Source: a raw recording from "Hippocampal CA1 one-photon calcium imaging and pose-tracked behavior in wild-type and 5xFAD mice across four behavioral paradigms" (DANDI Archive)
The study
The authors imaged dorsal CA1 through a GRIN lens with a head-mounted miniscope in freely moving mice, in three kinds of open field and a contextual fear task. In some tasks, wild-type and 5xFAD (Alzheimer's model) mice received saline or the NMDA-receptor blocker MK-801. The collection is for asking how CA1 cells represent place, movement, objects and context across days, genotypes and treatments.

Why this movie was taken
It is one session of many: wild-type male F36, 13 months, day 2 of 3 in a round 98 cm arena, after MK-801 (0.3 mg/kg). GCaMP6s brightens as calcium rises in active neurons. Left: fluorescence. Right: dF/F above each pixel's 30th percentile, diffuse background removed, black 0 to white +36.6%; field-wide changes show only on the left. The 59.43 s clip starts 611 s into the session, about 14 min after injection; 178 frames, each averaging 10 (about 0.34 s), so fast events blur. Pixels 2.42 µm. Motion-corrected by the authors; lossy compression leaves blocky texture. Scored: faster running near 24-26 s, mostly 1 cm/s from 40 s; centre zone 0-1.4 and 24.6-32.5 s; rearing 21.4-22.0 s.

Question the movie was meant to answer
Which CA1 cells are active, when and where in the field, as the mouse explores under MK-801?

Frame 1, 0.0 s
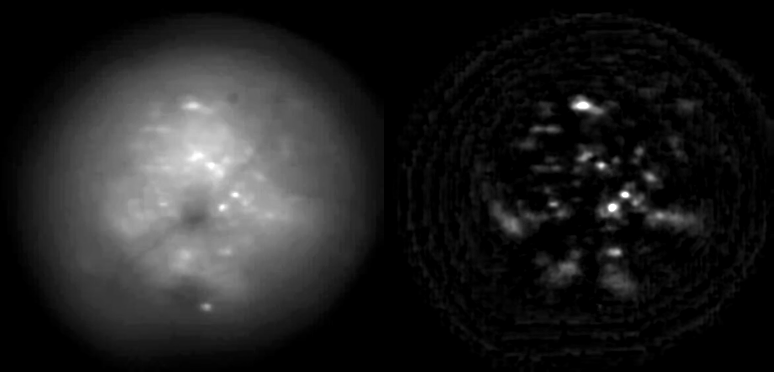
Pyramidal neurons of dorsal CA1 are the likely main players here: they integrate input from CA3 and entorhinal cortex, and in other recordings many fire as place cells when the animal crosses particular locations. The CAG promoter is not restricted to them, so some sources may be interneurons. Spiking opens voltage-gated calcium channels, and GCaMP6s reports the calcium rise, outlasting the spikes by a second or more, so a bright cell may have fired slightly earlier. MK-801 blocks open NMDA-receptor channels, which support synaptic plasticity and dendritic excitation and also drive interneurons. Its net effect on CA1 firing is therefore hard to predict; another miniscope study found weaker CA1 fluorescence and more correlated cells (PMC11592077). Without a saline comparison this clip cannot isolate it.

About 14 minutes after injection, with the mouse in the centre zone, CA1 is sparsely active. A few compact, probably somatic sources stand well above their own baselines, including two near neighbours beside the central dark patch and a strong one farther off, while most of the field stays quiet. Broader, dimmer patches probably come from out-of-focus cells or neuropil. One isolated cell far from this group is bright in raw fluorescence but absent from dF/F, so it is near its baseline, not newly active. The dark patch and thin dark lines are probably blood vessels absorbing light. One frame cannot show whether these signals are rising or decaying.

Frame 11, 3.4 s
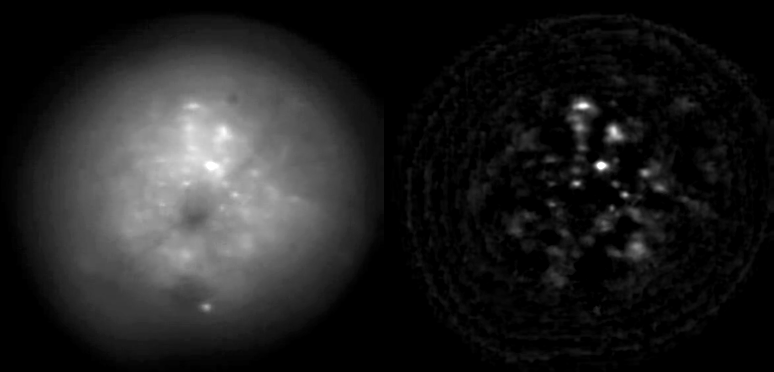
The active set of CA1 cells turns over within about 3 s. The two neighbours beside the dark patch lose most of their signal by 3.4 s, so at the start they were at or past their peak. Their gradual fall fits firing that has slowed or stopped while pumps and exchangers clear calcium and GCaMP6s slowly releases it.

Other cells take over at different times. A source toward the strong distant cell rises by 0.7 s, peaks near 1.0-1.7 s, then fades. A small source peaks around 2.4 s, and a cell that was modestly active at the start jumps up by 2.7 s and stays bright, probably after a spike burst. The strong distant cell dims only slightly, which suggests continued firing. The broad side patches fade.

The mouse left the centre zone at 1.4 s, so some of this turnover could be place-related, but the first riser began before that, and a single pass cannot separate place from movement or chance.

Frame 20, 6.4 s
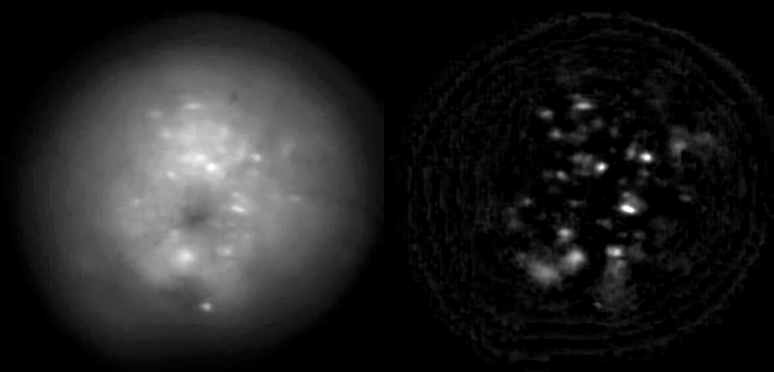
CA1 keeps handing activity from one small group of cells to another rather than firing as a whole. Cells and patches active at 3.4 s decline while others join at separate times: a source near the dark patch flares at 4.7 s and is weaker by 5.4 s, two compact cells brighten by 5.4 s, another by 6.0 s, and one between the dark patch and the isolated baseline cell jumps by 6.4 s. Of the 5.4 s pair, the cell beside the dark patch keeps brightening, which suggests continued firing; the other stays bright.

The cell that switched on by 2.7 s dims until 4.7 s, rebounds at 5.4 s, then declines again, so it probably fired a second burst. The strong distant cell fades gradually, so the continued firing suggested earlier has probably slowed.

A broad patch builds from 4.4 s and persists, probably out-of-focus cells or neuropil. New activity lies increasingly toward the isolated cell, but neighbouring CA1 cells generally do not map neighbouring places, so this may be chance.

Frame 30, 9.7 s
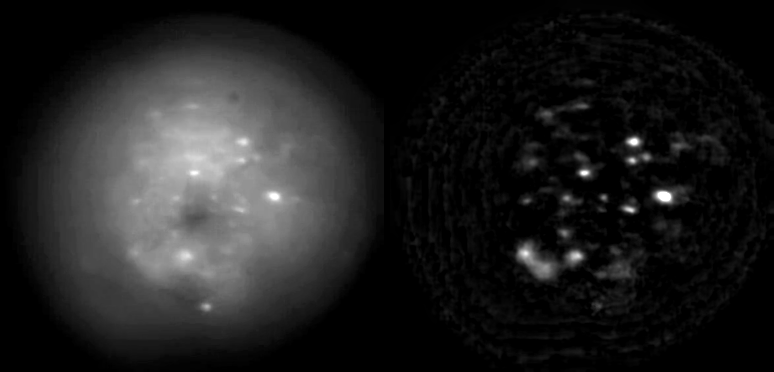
One CA1 cell gives the strongest response so far, in two steps. Lying farther from the dark patch than the flaring cell beside it, it appears by 7.1 s, holds roughly steady to 9.1 s, then jumps by 9.7 s, also in raw fluorescence. It probably kept firing modestly, then fired a stronger burst that added calcium before the first load had cleared. Such transients after MK-801 suggest that AMPA-receptor drive and voltage-gated calcium entry can suffice, though the extent of NMDA-receptor block is unknown.

The handover continues around it. A second cell starts by 7.1 s, strengthens by 8.1 s and persists; another joins by 8.7 s, and a neighbour of the second cell brightens by 9.1 s. Meanwhile, several cells active at 6.4 s fade, including the one beside the dark patch. A broad patch extends along one edge from 8.1 s, probably as out-of-focus cells or neuropil become active.

These newcomers lie away from the isolated cell, so the earlier drift toward it was probably chance.

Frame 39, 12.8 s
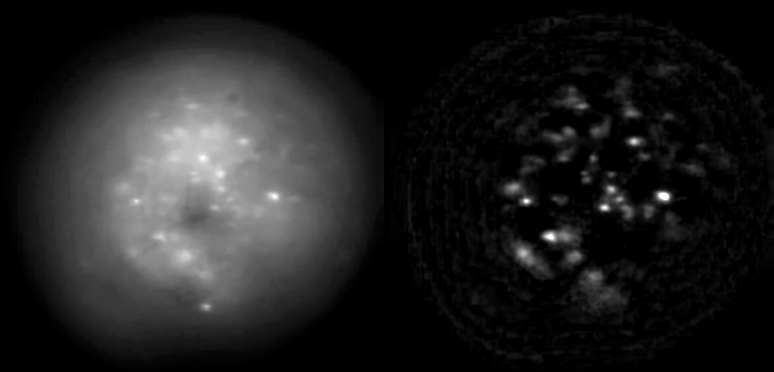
CA1 shifts from staggered handover toward broader recruitment as the mouse slows from about 7 to 2 cm/s near 12 s. Until 11.8 s cells still join singly: one across the dark patch from the strongest cell jumps by 10.7 s and stays bright, and another lights up above the dark patch by 11.8 s. Then a cluster between the dark patch and the strongest cell emerges at 12.1 s and resolves into several compact sources by 12.8 s. By then, a separate cell beside the elongated patch has also switched on strongly, and several softer patches have appeared elsewhere.

Raw fluorescence also rises around many of these sources, so shared excitatory input or a brief release from inhibition may be recruiting many cells together. Slowing is when sharp-wave ripples become commoner in other recordings, so such an event is possible, but it cannot be identified without electrical recording, and a small focus shift could contribute.

The strongest cell dims slowly in raw fluorescence while its dF/F remains near the display ceiling until 12.1 s, consistent with gradual calcium clearance, perhaps with some continued firing. Most of the other compact cells bright at 9.7 s fade, so turnover continues alongside recruitment.

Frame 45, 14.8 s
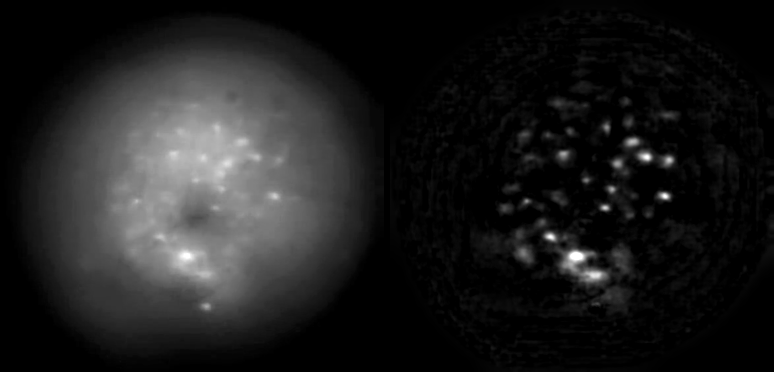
The broad recruitment subsides, and CA1 returns to staggered handover among stronger, more discrete responses. The cluster between the dark patch and the strongest cell weakens, as do many softer patches and the raw glow above the dark patch. This fits a brief shared drive whose calcium is now clearing, though the slow indicator hides when firing stopped.

The largest new event is in a neighbouring pair between the dark patch and the isolated baseline cell. Weak at 12.8 s, both strengthen by 13.8 s, peak near 14.1-14.4 s and begin to dim; the raw signal rises too. Common input could explain their joint rise, but scattered light may exaggerate it.

On the opposite side of the dark patch, one cell near the strongest switches on by 13.8 s. An older responder nearby dims, then rebounds by 14.8 s, probably after renewed firing, as two more neighbours join. A focus shift alone would not readily produce these separate onset times.

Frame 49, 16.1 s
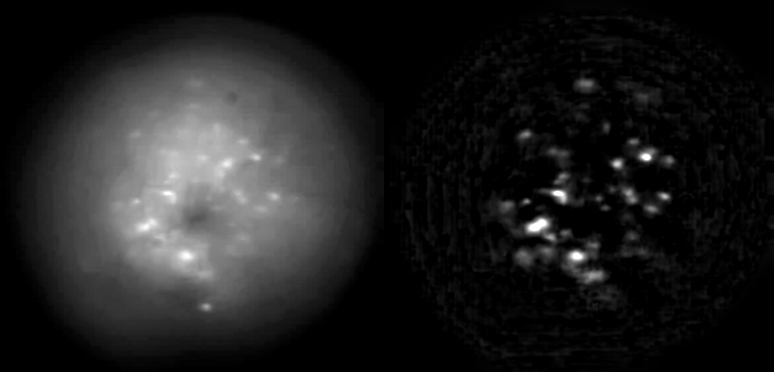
CA1 activity passes to a new group beside the dark patch, on the side facing away from the cells that joined at 13.8-14.8 s. An elongated source appears by 15.1 s and strengthens steadily to 16.1 s, when it looks like two touching lobes, perhaps adjacent cells. A roughly one-second climb is slower than GCaMP6s usually rises after a single brief burst, so repeated firing is likely. A second source nearby stays weak until 15.4 s, then climbs sharply, so the two do not simply share one onset. Its curved shape with a thin tail could be a soma with a process, or overlapping cells partly shadowed by a vessel. Both also brighten in raw fluorescence.

The strong pair nearer the isolated cell dims only gradually, fitting slow calcium clearance. Across the dark patch, one cell stays bright while two of its neighbours fade, so its firing probably outlasts theirs. A new source near the field's far edge also persists from 15.4 s, showing that recruitment remains scattered.

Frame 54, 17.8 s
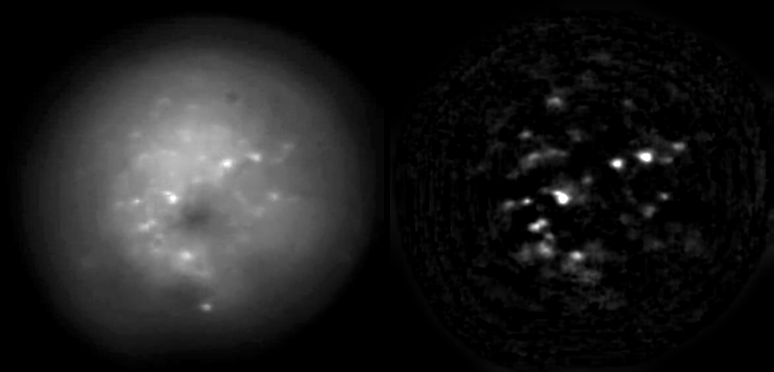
CA1 keeps handing activity on while cells active at 16.1 s quiet down, and now at least two cells seem to fire again or join late. Across the dark patch, a cell that was moderately active at 16.1 s jumps by 16.5 s, peaks near 16.8 s and begins to fade. Its neighbour, which had stayed bright, dims until 17.5 s, then jumps by 17.8 s, probably after a new burst. Their staggered peaks argue against one shared drive.

The curved source beside the dark patch dims to 17.1 s, then a second lobe lights up by 17.5 s and outshines the first at 17.8 s. This favours the overlapping-cells reading over one soma with a process. The elongated source nearby fades into two distinct lobes, supporting adjacent cells there too.

The pair nearer the isolated cell keeps fading. From 16.8 s the background glow of the tissue also sinks, by about 10% within a second, while the mouse stays nearly still. Less activity in neuropil and deeper cells could cause this, but a focus change could too, and it may also explain the faint curved band that emerges from 17.1 s.

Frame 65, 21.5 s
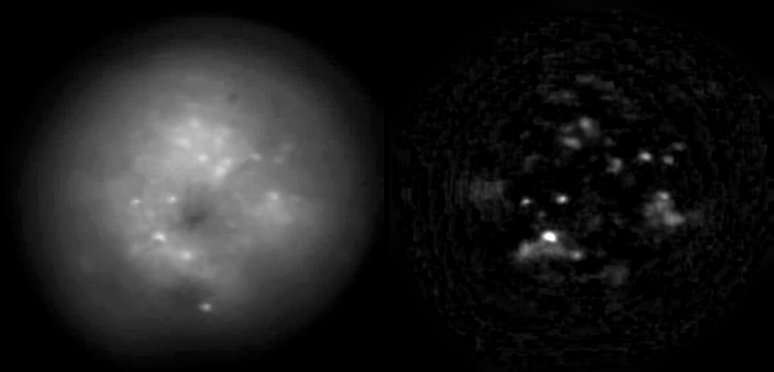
CA1 first winds down across the whole field, then recruits a new mix of cells and diffuse sources, while the mouse moves at only 1-3 cm/s along the wall. From 17.8 to 20.1 s most active cells fade almost without replacement, apart from a small cell on the far side of the dark patch that appears by 19.5 s. The diffuse raw glow falls too, ending about 17% below its 16.8 s level, so neuropil and out-of-focus cells probably quiet along with the compact ones, though a focus change could mimic this. The curved source's newer lobe fades over about 3 s as its partner disappears, further supporting overlapping cells. This smooth decay fits calcium clearance after firing has slowed.

About half of the lost raw glow returns between 20.1 and 20.8 s. In the same interval a cell between the fading elongated source and the pair nearer the isolated cell brightens strongly, probably after a burst. A broad patch rises beside it and outlasts its initial jump, another grows across the dark patch, and soft sources gather elsewhere by 21.5 s. This joint return fits shared input, though a focus shift could contribute. Rearing is scored from 21.4 s, so the recruitment began before it and may reflect preparatory movement or coincidence.

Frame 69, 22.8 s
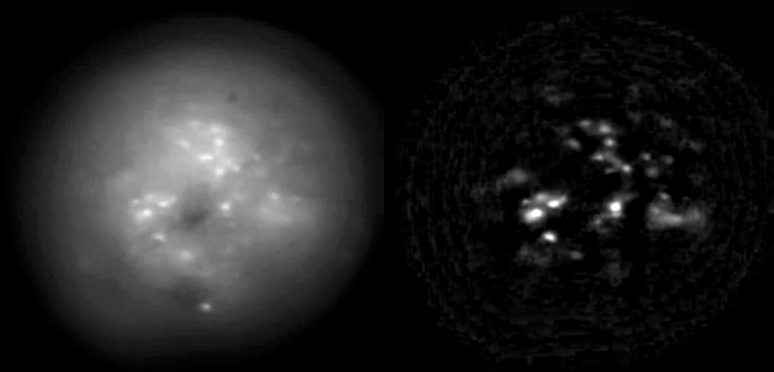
CA1 recruitment now becomes sharper and more synchronous, as compact cells on both sides of the dark patch switch on within about a second while the mouse begins to move off. Beside the strong cell from 20.8 s, a group emerges at 22.2 s. One member climbs through 22.5 s and another jumps only at 22.8 s, so they share a period of activity but not a single onset. Across the dark patch, weak sources appear by 21.8 s, then one brightens abruptly at 22.8 s, probably after a burst. Above the patch, several sources build from 21.8-22.2 s and a further cell joins at 22.8 s.

These compact rises also appear in raw fluorescence while the 20.8 s cell and its broad patch fade, so a focus shift alone is unlikely. Shared excitatory drive or disinhibition could bring different cells to threshold at different moments. The strongest jumps follow the end of scored rearing at 22.0 s, but they also coincide with the mouse speeding up from about 3 to 8 cm/s and leaving the wall at 22.6 s. Rearing, renewed locomotion and the new position therefore cannot be separated, and indicator lag adds further doubt about when firing began.

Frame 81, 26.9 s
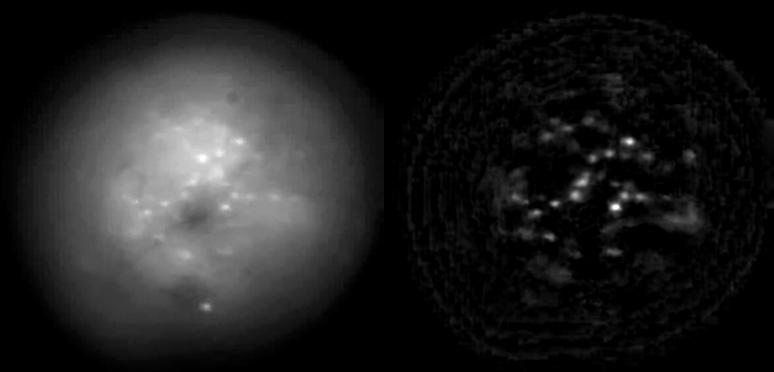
CA1 replaces the post-rear group with a more scattered set of cells as the mouse runs into the centre zone. The group beside the dark patch stays bright to 23.5 s, then fades over about 3 s, fitting calcium clearance. Its decline is visible by 24.2 s, so firing probably slowed before most of the scored run.

Across the dark patch, the cell that switched on at 22.8 s strengthens through 23.5-24.2 s and remains bright at 26.9 s, suggesting continued or repeated firing. A neighbour peaks near 24.8 s and dims, so the two are not simply one source.

Above the dark patch, one cell brightens at 24.8 s, weakens, then rebounds at 26.2 s, probably after another burst. A second joins at 26.2 s and persists, and a close pair nearer the patch appears at 26.9 s as raw signal above it rises. Running and centre entry overlap, so speed and place cannot be separated; a small focus shift may also shape the simultaneous late changes.

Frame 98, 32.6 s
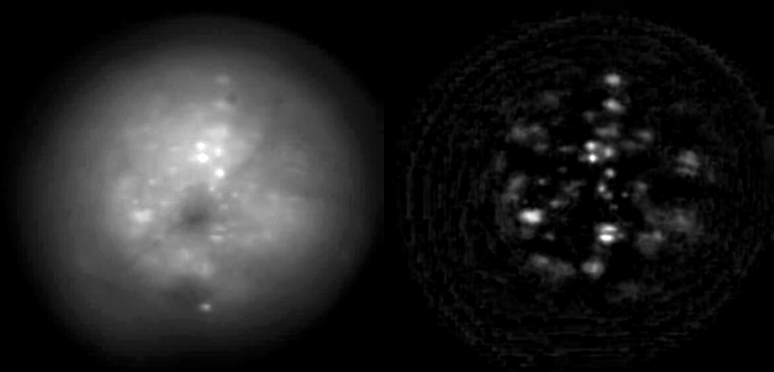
CA1 recruits a strong new group during the centre visit after the scored run has ended, while the mouse still moves at about 5-9 cm/s, so fast running is not needed for it. Above the dark patch, two neighbours that were weak at 26.9 s jump by 27.9 s, in raw fluorescence too. One fades over about 2 s, while the other stays strong to 30.6 s before dimming. A third beside them brightens by 32.6 s. Different firing durations probably underlie this, so shared input alone does not set the response.

Farther from the patch, a source appears by 28.9 s and persists; its neighbour weakens by 30.6 s, then recovers, probably through renewed firing. Two cells nearer the patch flare together at 30.9 s, peak near 31.2 s and lose much of their dF/F over the next second, fitting a brief burst. Meanwhile, a broad source across the patch brightens from 31.2-31.6 s, and a double-lobed source strengthens by 32.6 s.

Some persistent signals could reflect centre location, but their staggered onsets within one visit leave that untested.

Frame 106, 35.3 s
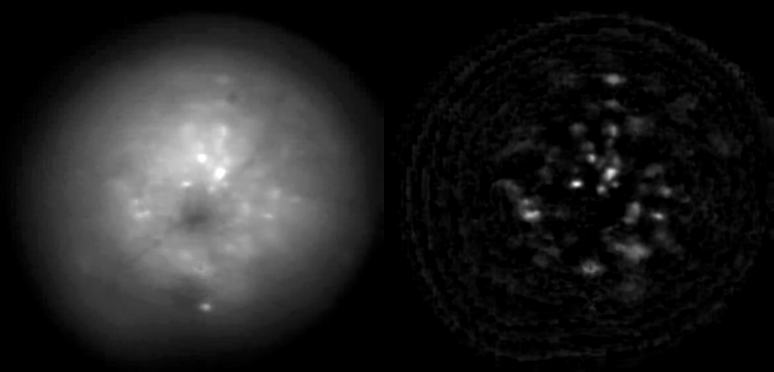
CA1 hands activity to a new set of cells just after the mouse leaves the centre zone at 32.5 s. The double-lobed source beside the dark patch stays strong at 32.9 s, has dimmed sharply by 33.6 s and is nearly gone by 34.9 s, so its firing probably stopped near the exit. Its lobes fade together, suggesting shared input or one cell crossed by a vessel.

By 33.6 s, one previously weak cell just above the patch jumps and another switches on farther out to the side, both also in raw fluorescence. The first stays bright, suggesting continued firing, while the second fades after 34.2 s. A compact cell across from the first appears by 34.9 s, probably after a burst. The strong source on that side holds to 34.2 s, then dims as a fainter neighbour becomes distinct.

Diffuse patches fade early, then a different one builds by 35.3 s, probably neuropil or out-of-focus cells. A focus shift could contribute, but not readily explain these separate onsets. The mouse also speeds up to about 13 cm/s from 34 s and reaches the wall at 35.0 s, so place and speed change together, and one exit cannot establish place coding.

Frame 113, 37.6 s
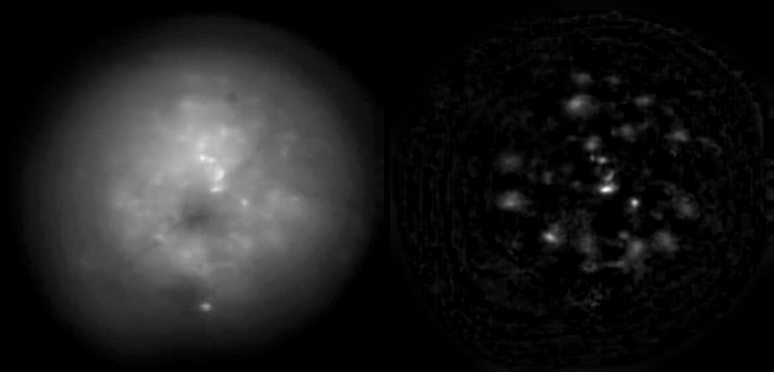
CA1 passes activity through two quick recruitment steps as the group active at 35.3 s quiets, while the mouse, now by the wall, slows from about 13 to 4 cm/s near 36 s. By 35.9 s, one cell on each side of the dark patch jumps, in raw fluorescence too. Both rise within about one frame, so shared input is possible, though coincidence would look the same. Their later courses differ: one is brightest at 35.9-36.3 s and clearly dimmer by 36.9 s, while the other changes little until 37.3 s, probably because it keeps firing longer.

By 36.9 s, a compact cell just above the patch switches on strongly. Its immediate neighbour, which had been fading, rebounds and then weakens again by 37.6 s, fitting a brief second burst, while the new cell dims only slightly. The compact cell that appeared by 34.9 s is nearly gone by 36.9 s.

The background glow of the whole field falls by about 8% between 35.9 and 37.6 s. Its drop with slowing fits quieter neuropil, though a small focus shift could also lower it and soften the broad sources that emerge late, one far above the patch by 37.6 s.

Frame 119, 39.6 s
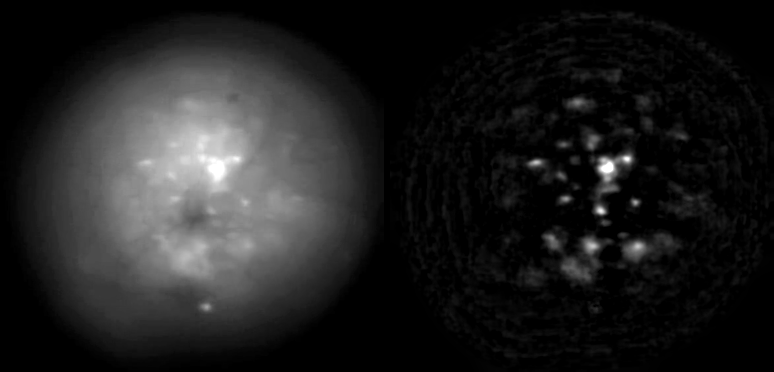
CA1 builds to a concentrated burst of activity above the dark patch, through successive recruitment rather than one shared onset. At 37.9 s a cell farther above the patch jumps, then dims within about a second, fitting a brief burst. A source off to one side joins by 38.3 s and persists. By 38.6 s two closely spaced sources strengthen between the first cell and the fading 36.9 s responder, and a neighbour beside them joins by 38.9 s.

One of the close pair keeps climbing until 39.6 s, becoming very bright in raw fluorescence too, so it probably fires repeatedly, adding calcium faster than it is cleared. Its apparent merger with its partner probably reflects scattered light, with both cells possibly active.

Meanwhile, a small source nearer the patch switches on by 39.3 s and a broader one across it by 39.6 s. The mouse is approaching its slow period, when ripples are commoner in other recordings, but onsets spread over nearly 2 s do not fit a single ripple.

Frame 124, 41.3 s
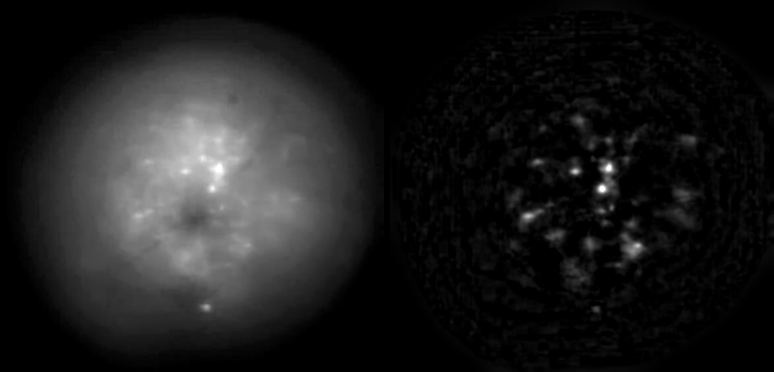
CA1 keeps recruiting cells one after another as the mouse settles to about 1 cm/s, so sustained running is not needed for this handover. The brightest cell from 39.6 s dims gradually and still stands out at 41.3 s, while its apparent partner nearly vanishes. These separate time courses support two active cells rather than scattered light alone.

An elongated source to one side of the dark patch emerges at 40.0 s, strengthens by 40.6 s and persists; its thin tail could be a process or a second cell. A compact cell between it and the brightest cell is clear by 40.6 s and strengthens at 41.0 s. Just above the patch, another jumps at 41.0 s and brightens further, probably through continued firing. All three also show in raw fluorescence.

Across the patch, broad sources mostly fade, although one sharpens near 40.3 s. The slowing may have changed which inputs reach CA1, but staggered onsets again argue against one shared ripple.

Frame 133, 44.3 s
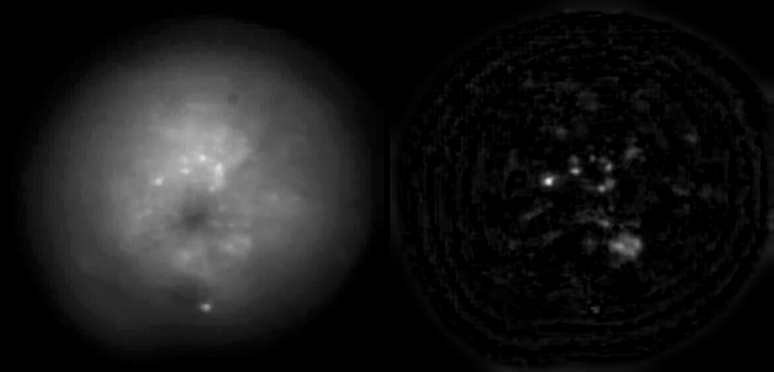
CA1 activity winds down as the mouse stays slow, leaving one strong new compact responder and a growing broad source. The two bright cells above the dark patch hold to 41.6 s, then dim steadily over the next 2-3 s, as do the elongated source and most soft patches. This fits calcium clearance after firing has slowed. The raw glow of the whole field also falls, by about 11% from 41.3 to 44.3 s, so the quieting probably extends to neuropil and out-of-focus cells, although a focus change could contribute.

Between the elongated source and the compact cell from 40.6 s, a cell is faint at 43.0 s, jumps by 43.3 s and stays bright to 44.3 s, probably after a burst with some continued firing. The compact cell itself dims, then partly recovers by 43.6 s, perhaps through renewed firing.

Across the patch, a source with a sharp core becomes broader and stronger by 43.0-43.6 s, then dims slightly. Several overlapping or out-of-focus cells may be joining it. The earlier lull at 18-20 s also fell in a slow stretch, so low speed may favour quiet; yet at 12-18 s the mouse was equally slow while CA1 recruited many cells, so slowness alone does not impose it.

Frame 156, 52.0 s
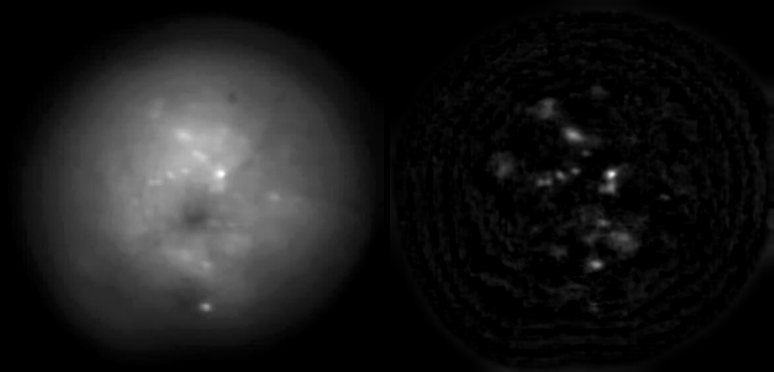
CA1 comes out of its lull through renewed recruitment while the mouse moves at only about 1 cm/s, so slowness alone does not keep it quiet. A diffuse source above the dark patch grows by 45.7 s. Then three compact cells join in turn: a strong one well off to the side rises from 46.3 s and is bright by 46.7 s, and one within the diffuse source and one farther above follow at 47.0 s, the upper cell peaking by 47.3-47.7 s. The side and upper cells are clear in raw fluorescence. Onsets spread over about 0.7 s do not fit a single ripple lasting about a tenth of a second, though several events or slower shared input could recruit such separated cells. The side cell then fades over about 5 s, fitting slow calcium clearance, while the upper cell holds to 48.3 s before declining.

Handover continues, but more sparsely than before the mouse slowed: a source toward the isolated baseline cell emerges by 49.0-49.4 s and persists, and by 50.7 s a cell above the patch jumps while a short row beside it becomes distinct. The row fades by 52.0 s, but the jumping cell stays bright, probably through longer firing. An elongated source farther above joins last.

